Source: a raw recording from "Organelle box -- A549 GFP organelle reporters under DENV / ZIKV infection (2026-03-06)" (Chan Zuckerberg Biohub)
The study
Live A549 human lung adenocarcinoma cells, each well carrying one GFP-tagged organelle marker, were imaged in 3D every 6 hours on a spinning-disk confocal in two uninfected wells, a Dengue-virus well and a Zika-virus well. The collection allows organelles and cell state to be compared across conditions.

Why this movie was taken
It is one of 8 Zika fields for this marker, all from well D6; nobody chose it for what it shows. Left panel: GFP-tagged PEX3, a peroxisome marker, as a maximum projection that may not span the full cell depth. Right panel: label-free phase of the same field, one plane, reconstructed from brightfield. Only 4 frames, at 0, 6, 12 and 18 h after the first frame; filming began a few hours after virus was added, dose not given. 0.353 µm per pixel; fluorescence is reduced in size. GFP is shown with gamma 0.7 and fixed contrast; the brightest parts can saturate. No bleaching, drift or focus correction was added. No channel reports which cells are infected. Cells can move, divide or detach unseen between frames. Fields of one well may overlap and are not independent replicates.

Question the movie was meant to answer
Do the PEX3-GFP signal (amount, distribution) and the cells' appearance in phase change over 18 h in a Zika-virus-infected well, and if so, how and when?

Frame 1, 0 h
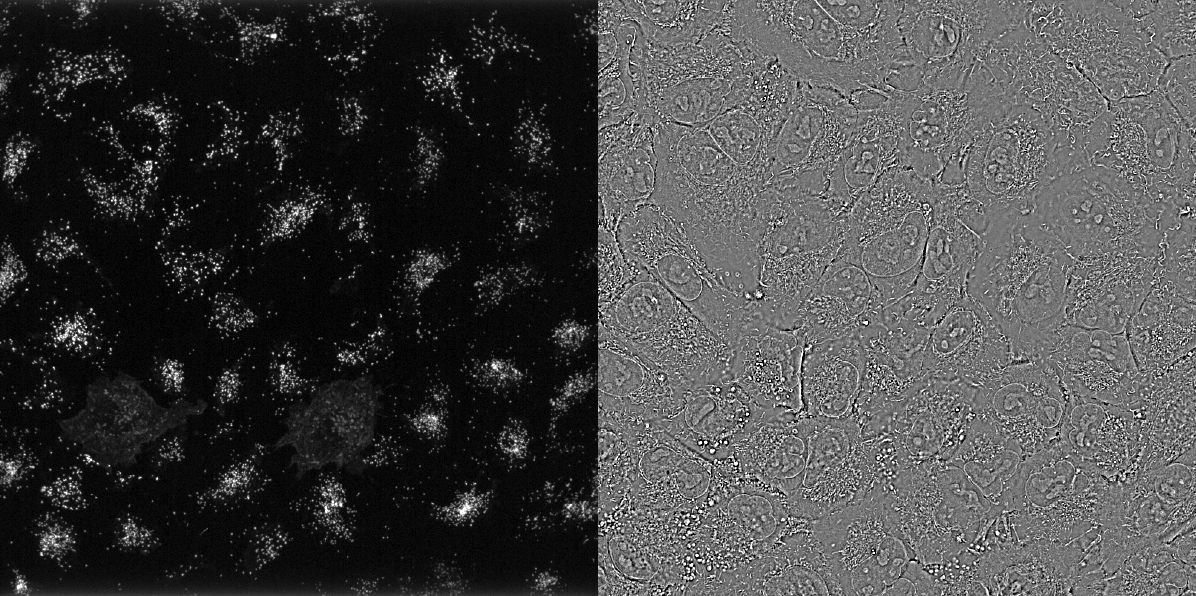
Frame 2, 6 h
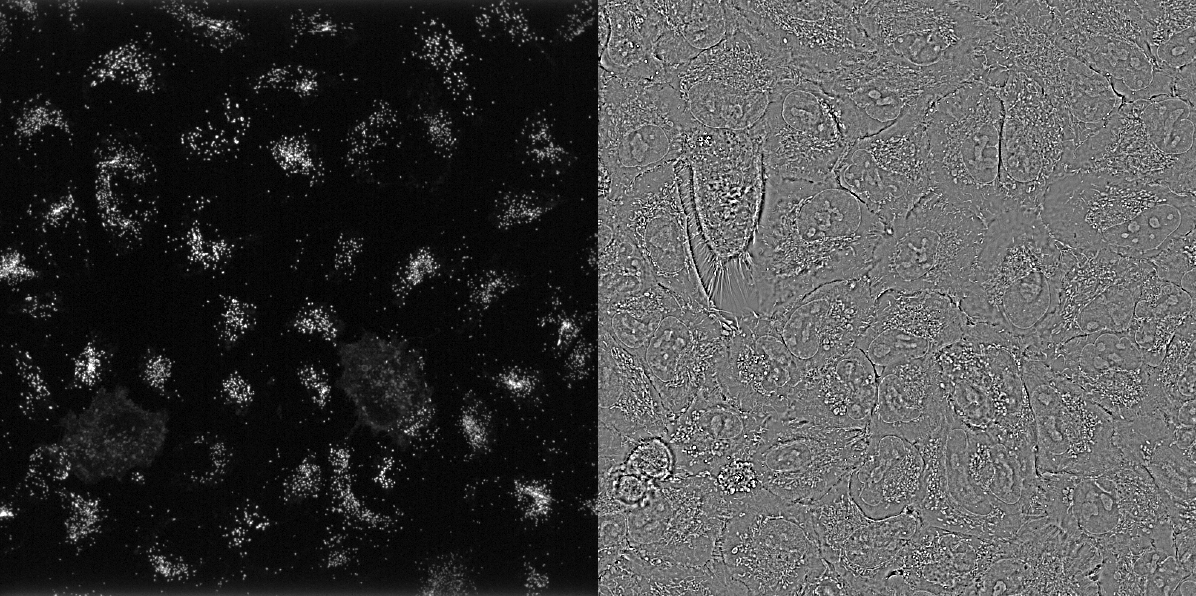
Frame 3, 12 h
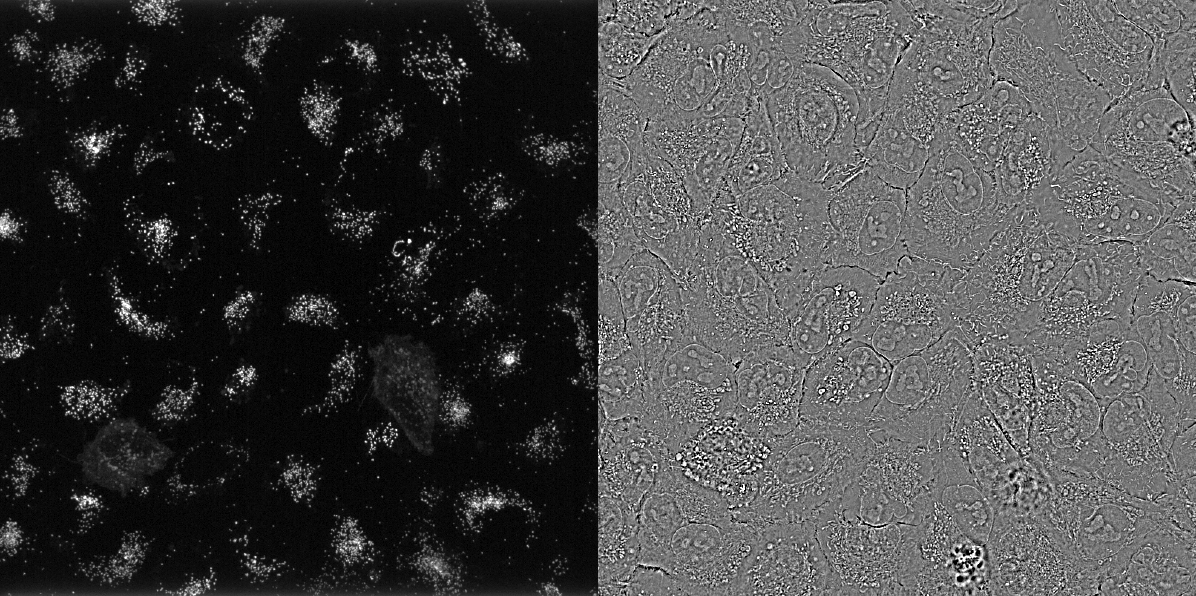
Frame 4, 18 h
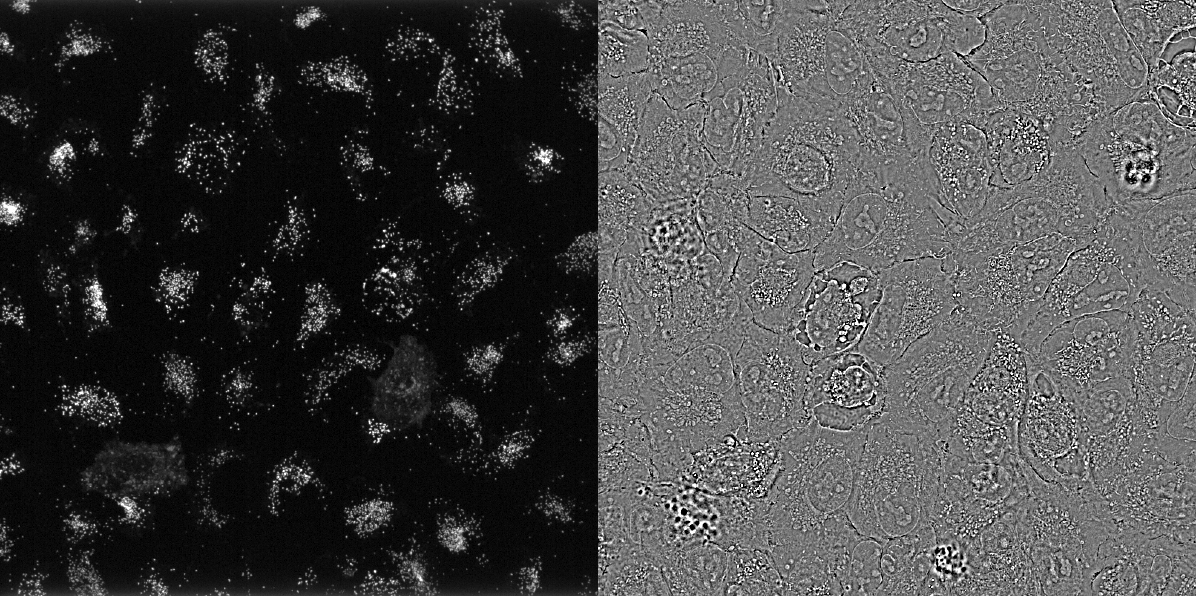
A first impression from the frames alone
The cells with diffuse PEX3 signal are also among the most vesicle-packed cells in phase from the start. At each time the two cells with dim, diffuse signal and only faint specks overlie or closely match coarsely granular cells in phase, so the two traits appear linked rather than acquired late. Few functional peroxisomes would be one explanation: without peroxisomes, PEX3 is known to be degraded or mistargeted, and lipid handling is impaired, so the vesicles could be lipid droplets or lysosomes. Equally, old, stressed or senescent cells rich in lipofuscin would be both granular and autofluorescent. Similar diffuse cells exist in an uninfected well, so virus is not needed. Both cells later shrink, which may mean this state is fragile.

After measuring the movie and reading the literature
Diffuse "PEX3" cells: probably wrong label, not peroxisome-poor
Two oddly glowing cells in this Zika-virus well are grainier than most neighbours, but similar cells in an uninfected well are only slightly so, and the smooth glow reaching the cell edge and thin protrusions fits a stray cell line or faulty tag better than cells that lost peroxisomes; this cause is inferred, not tested.

In this Zika-well field two A549 cells differ at all four times: their GFP is a dim continuous sheet with faint specks, while neighbours carry bright separate peroxisomes. This is a distinct state: their haze is 12-23 units, whereas none of 157 ordinary discs in the movie reaches 10. In phase the two cells are granular. At 0 h they rank at the 87th percentile with whole-cell masks, but the 90th and only 67th with smaller discs; at 12 and 18 h they exceed every ordinary disc. So the granularity is moderate at the start and increases. Their GFP outlines shrink by about 19 and 27%.

Does the link generalise? The diffuse state recurs in one of five other movies, as a group of about three cells in an uninfected well; four movies show none. There, 10 of 11 cell-frames lie above the ordinary median, but only one exceeds all ordinary cells, and it is blebbing; empty ground in the comparison discs may inflate the ranks. The data therefore allow a weak association, based on about five cells in all, and do not establish that the traits are linked.

What is the diffuse state? The causal tests (peroxisome co-markers, spectrum, genotype, a movie of another line) cannot be run here. The first reader's peroxisome deficiency is disfavoured: PEX3-GFP in PEX3-deficient human cells goes to mitochondria before peroxisomes reform (PMC4172262), no mitochondrial network is seen, and GFP per area is not reduced. Lipofuscin should coincide with phase granules; two of eight main cell-frames show a small correlation and the rest none, a weak test given one phase plane.

The sheet reaches the cell edge and filopodia with little loss. The same experiment used an ATP1B3 line, a subunit of a pump that resides at the plasma membrane and cycles through endosomes. I infer that stray cells of another line, or a mis-tagged clone, entered the PEX3 culture (about 65%; ATP1B3 in particular about 35%). Evidence against a pure membrane label: no bright rim, signal rising inward in the control, no enrichment where two such cells touch, and one control nucleus that is not dim. A cytosol-plus-endosome line such as VPS35 therefore remains possible. The maximum projection cannot separate thin cytosol from membrane, but it could not create discrete cells.

Virus is not needed, since the state exists at 0 h and in an uninfected well. Reported flavivirus loss of peroxisomes (PMC8874546) is a different matter. No paper accompanies the data. Practical value: exclude such cells from PEX3 measurements in this archive.

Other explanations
1. Peroxisome-deficient cells with mistargeted PEX3-GFP (first reader), about 10%. For: few bright puncta; granular; weak granularity excess in the control too (10 of 11 cell-frames above median). Against: in PEX3-deficient human cells PEX3-GFP goes to mitochondria before peroxisomes reform (PMC4172262), and no mitochondrial network is seen; GFP per area is not reduced. Decisive test (catalase/PMP70) not possible here.
2. Lipofuscin/senescent autofluorescence, about 5%. For: granular in phase. Against: GFP specks do not consistently coincide with phase granules: of 8 main cell-frames one reaches r=0.097 and one 0.084 (about 3 SD), the rest within noise; smooth sheet into filopodia. The test is weak: max projection vs one phase plane. No spectrum.
3. Cytosol-plus-endosome reporter (VPS35 or ATG101 carry-over), about 15% and included in the 65%. For: specks on a haze, dark nuclei in the main cells, signal rising inward in the control. Against: signal stays strong at thin edges.
4. PEX3-GFP expression/targeting variant of genuine PEX3 cells, about 15%. For: GFP total similar. Against: almost no intermediates.
5. Virus effect, under 3%: present at 0 h and in an uninfected well. It could still contribute to the later rise in granularity; not testable with two cells.
6. Chance or stress for the granularity link: likely; 2 cells, moderate ranks at 0 h (67th-90th).

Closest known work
Nearest: PMC4172262 (opened): PEX3-GFP in PEX3-deficient human cells, or at high expression, is on mitochondria. Same: PEX3-GFP off peroxisomes. Differs: here a smooth sheet reaching the edge. Left as new: nothing firm, only rare diffuse cells of untested origin in this archive.
PMC8874546 (opened): DENV/ZIKV infection and capsid lower peroxisome number, including in A549. Differs: here present at 0 h and without virus.
PMC8658024 (opened): PEX3 loss removes peroxisomes; nothing on granular phase appearance in the passages read.
PMC5560687 (opened): endogenous PEX3 is punctate and perinuclear, as in the ordinary cells here.
PMC11254989 (opened): Na,K-ATPase at plasma membrane and endosomes.
PMC12238565 (abstract only): high Pex3 in yeast clusters peroxisomes with lipid droplets around them; different organism and phenotype.

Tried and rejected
Automatic diffuse-cell masks also caught small dim patches of ordinary cells, so counts rest on large smooth masks plus inspection. GFP-speck vs phase-granule correlation: no consistent signal; ordinary clusters gave only 0.007-0.066 and NaN in some frames, so it is a weak test. Rim brightening as proof of plasma membrane: not found. Contact enrichment in the control: not found, 19.8 vs 16.1 per sheet. Nuclear dimming: failed in one control cell. A claim that control cells are not granular at all was dropped: 10 of 11 are above the median. PROJECTION/DISPLAY: a max projection can merge thin cytosol with membrane and flatten depth, so "membrane" cannot be separated from cytosol, and gamma 0.7 makes dim haze more visible (it was inverted for measurements). Neither creates two discrete cells among 157 ordinary discs with the same display. Saturation is under 0.1% of pixels.

